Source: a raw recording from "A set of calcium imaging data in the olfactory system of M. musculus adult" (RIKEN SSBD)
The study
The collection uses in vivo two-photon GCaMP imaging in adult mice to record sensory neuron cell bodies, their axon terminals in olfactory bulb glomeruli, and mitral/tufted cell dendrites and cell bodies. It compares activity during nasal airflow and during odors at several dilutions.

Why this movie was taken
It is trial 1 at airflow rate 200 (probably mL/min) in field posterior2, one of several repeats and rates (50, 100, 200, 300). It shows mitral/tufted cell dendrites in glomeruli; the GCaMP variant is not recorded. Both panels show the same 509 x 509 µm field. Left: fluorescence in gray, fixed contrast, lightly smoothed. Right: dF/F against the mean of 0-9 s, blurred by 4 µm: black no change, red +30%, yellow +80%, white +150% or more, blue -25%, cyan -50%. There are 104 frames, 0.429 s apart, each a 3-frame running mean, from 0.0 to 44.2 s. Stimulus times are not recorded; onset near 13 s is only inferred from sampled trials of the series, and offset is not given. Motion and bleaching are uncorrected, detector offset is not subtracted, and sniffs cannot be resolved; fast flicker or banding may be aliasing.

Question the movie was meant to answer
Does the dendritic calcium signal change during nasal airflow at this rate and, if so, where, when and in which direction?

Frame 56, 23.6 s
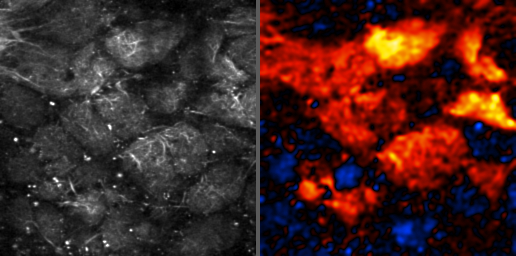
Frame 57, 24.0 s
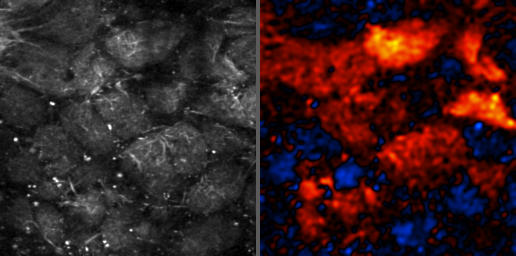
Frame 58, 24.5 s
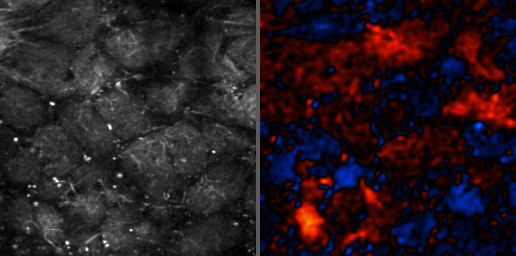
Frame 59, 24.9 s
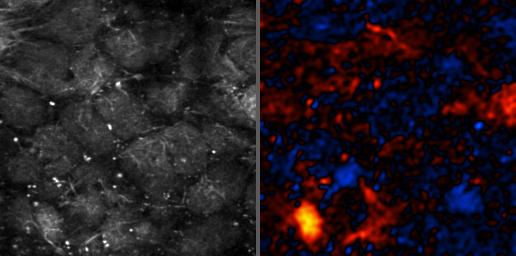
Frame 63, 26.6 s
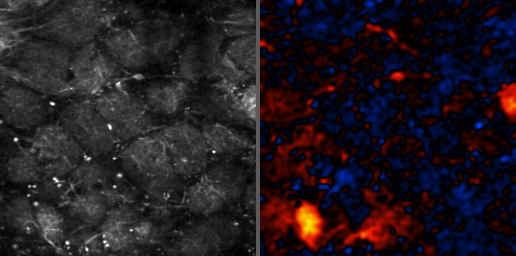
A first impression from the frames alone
Suppressed tuft produces a strong whole-glomerulus off-response. Seen: this tuft is below baseline during the response, rises from 24.0 s while its neighbours are collapsing, peaks near 85% around 25.3-25.7 s and tapers to about 25% by 30.5 s. The off-response is several times larger than the preceding dip and lasts far longer than the collapse of the driven tufts. Inference: release from inhibition, rebound firing, or sensory neurons that fire when flow or pressure drops. Notes report the same timing in three repeats.

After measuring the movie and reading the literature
One glomerulus brightens when nasal airflow apparently stops
In one field of one mouse's olfactory bulb, a single glomerulus that was dimmed by airflow through the nose brightened within about a second of the apparent end of the airflow in 6 of 6 trials, and the brightening was not larger when the dimming was stronger; its cause was not tested.

The cause of this signal could not be tested: there is no airflow trace, no trial of another duration, no no-airflow trial and no recording of this tuft's sensory axons. What can be shown is the response itself.

Most tufts in this field brighten when airflow starts at about 13 s and collapse near 24 s. The lower-left tuft does the reverse. In the main movie it sinks to -14%, rises from 23.7 s, peaks near +115% at 25.7 s and halves 3.4 s later. The same outline does this in 6 of 6 trials at four rates, all from one field of one mouse. Drift, saturation, ring and baseline controls are clean in the main movie. Single-plane frames and a 3-frame mean blur timing slightly but could not create it. The percentages depend on an unknown black level; the ranking does not.

The first reader suggested rebound from suppression, or sensory neurons that fire when flow drops. A rebound whose size follows suppression is not what I measure. Peaks are 144% at rate 50, where suppression was least, and 88% at rate 300. At rate 50 the tuft is already at +51% before offset and then jumps again, although the driven set had been at baseline on average for about 4 s and no block in the field fell by more than 9 points. That is one trial. The rise also starts later at higher rate, by up to about 0.7 s, as if something decays through a threshold.

Other measurements pull the other way. The step above the pre-offset level is roughly constant, so part of the inverse trend is activity already present at low rate. Another dipped tuft overshoots at rates 50 and 100, though not at 200 or 300. Outside the tuft, 42 of 121 dipped block-trials overshoot by more than 8%. Within the tuft, pixels that dip more tend to rise more, though in the core this holds mainly at rate 50. Rebound is therefore weakened, not excluded.

My reading, at about even odds, is a drive tied to falling flow, masked during strong flow by inhibition or by the flow itself. Rebound or release, perhaps from outside the plane, is the main rival.

Offset responses are known for odors: OFF responses occurred in 2% of 91 responding glomerular regions, and 4 of 7 inhibited juxtaglomerular cells rebounded (PMC3578271). What remains as possibly new is an airflow-offset case in mitral/tufted dendrites, across rates, for one glomerulus. The probable source paper could not be found in the open collection and may show it.

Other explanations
A. Post-inhibitory rebound or release from inhibition as the main cause (about 33%). FOR: points b-d above; the dip begins as the driven population peaks; the tuft climbs as the driven set wanes at 50 and 100; in 300_2 the rise trails the driven collapse. AGAINST: no growth of peak or step with suppression area over six trials; the jump in 50_3 without visible release; 99 of 120 off-responding block-trials outside the tuft had no dip beyond 8%. Blocks are not glomeruli and are not independent. Release by cells outside the plane or field is not excluded.
B. Odorant, CO2, humidity or temperature change when air stands still (about 12%). FOR: slow decay; mid-flow activity at rate 50. AGAINST: rise in about 1 s. Not testable here; it overlaps with the committed reading.
C. Event at a fixed time in the trial, or very late onset response (about 4%). FOR: all trials appear to share one duration, so the first reader's refuting test cannot be run. AGAINST: coincides with collapse of driven tufts at 100-300; start shifts with rate.
D. Motion, focus, bleaching, averaging or display (about 1%). AGAINST: same outline in 6 of 6 trials, at most 0.5 px shift in the main movie, weak ring.

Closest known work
NEAREST: PMC3578271 (Homma 2013, opened, passages). Same: in vivo two-photon OFF responses in 2% of 91 responding glomerular regions, 11% inhibited; 3% of responding juxtaglomerular cells OFF, with latency following stimulus duration; 4 of 7 inhibited cells rebounded. Differs: odor, not airflow; mostly juxtaglomerular cells, synthetic dyes; no flow-rate series. Left as new: an airflow-offset response in mitral/tufted dendrites of one glomerulus across four rates, with a peak that does not grow with suppression.
PMC6397952 (opened): mitral/tufted cells selective for concentration decrements; differs in odor at constant flow and spikes.
PMC8059884 (opened): suppressed mitral/tufted glomeruli, mostly with suppressed glutamate input; odors; no offset response in passages read.
PMC3027679 (opened): flow rate alters rat bulb activity; no flow-offset result in passages read.
PMC13116878 (opened): airflow shapes basal glomerular activity; plugging, steady state.
PMC12506969 (opened): airflow sensing and inhibitory network; behaviour.
PMC7335155 (opened): inhibitory responses in sensory neurons; odor mixtures.
PMC6596515 (Wu 2017, airflow patterns in the bulb): not in the open collection.

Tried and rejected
Off size scaling with suppression across trials: not found (n=6, confounded with rate). Dip depth predicting overshoot across blocks outside the tuft: no significant correlation in any of 6 movies (p 0.28-0.76, only 5-8 dipped blocks at 200/300). My earlier claim that dipped tufts lack overshoot: narrowed, true for 'supp' only at 200/300. Motion, saturation, duplicates: negative in the main movie. Neuropil bleed: ring too small. Latency shift as an effect of the pre-offset ramp: shift survives detrending. Brief excitation at flow onset: not seen.

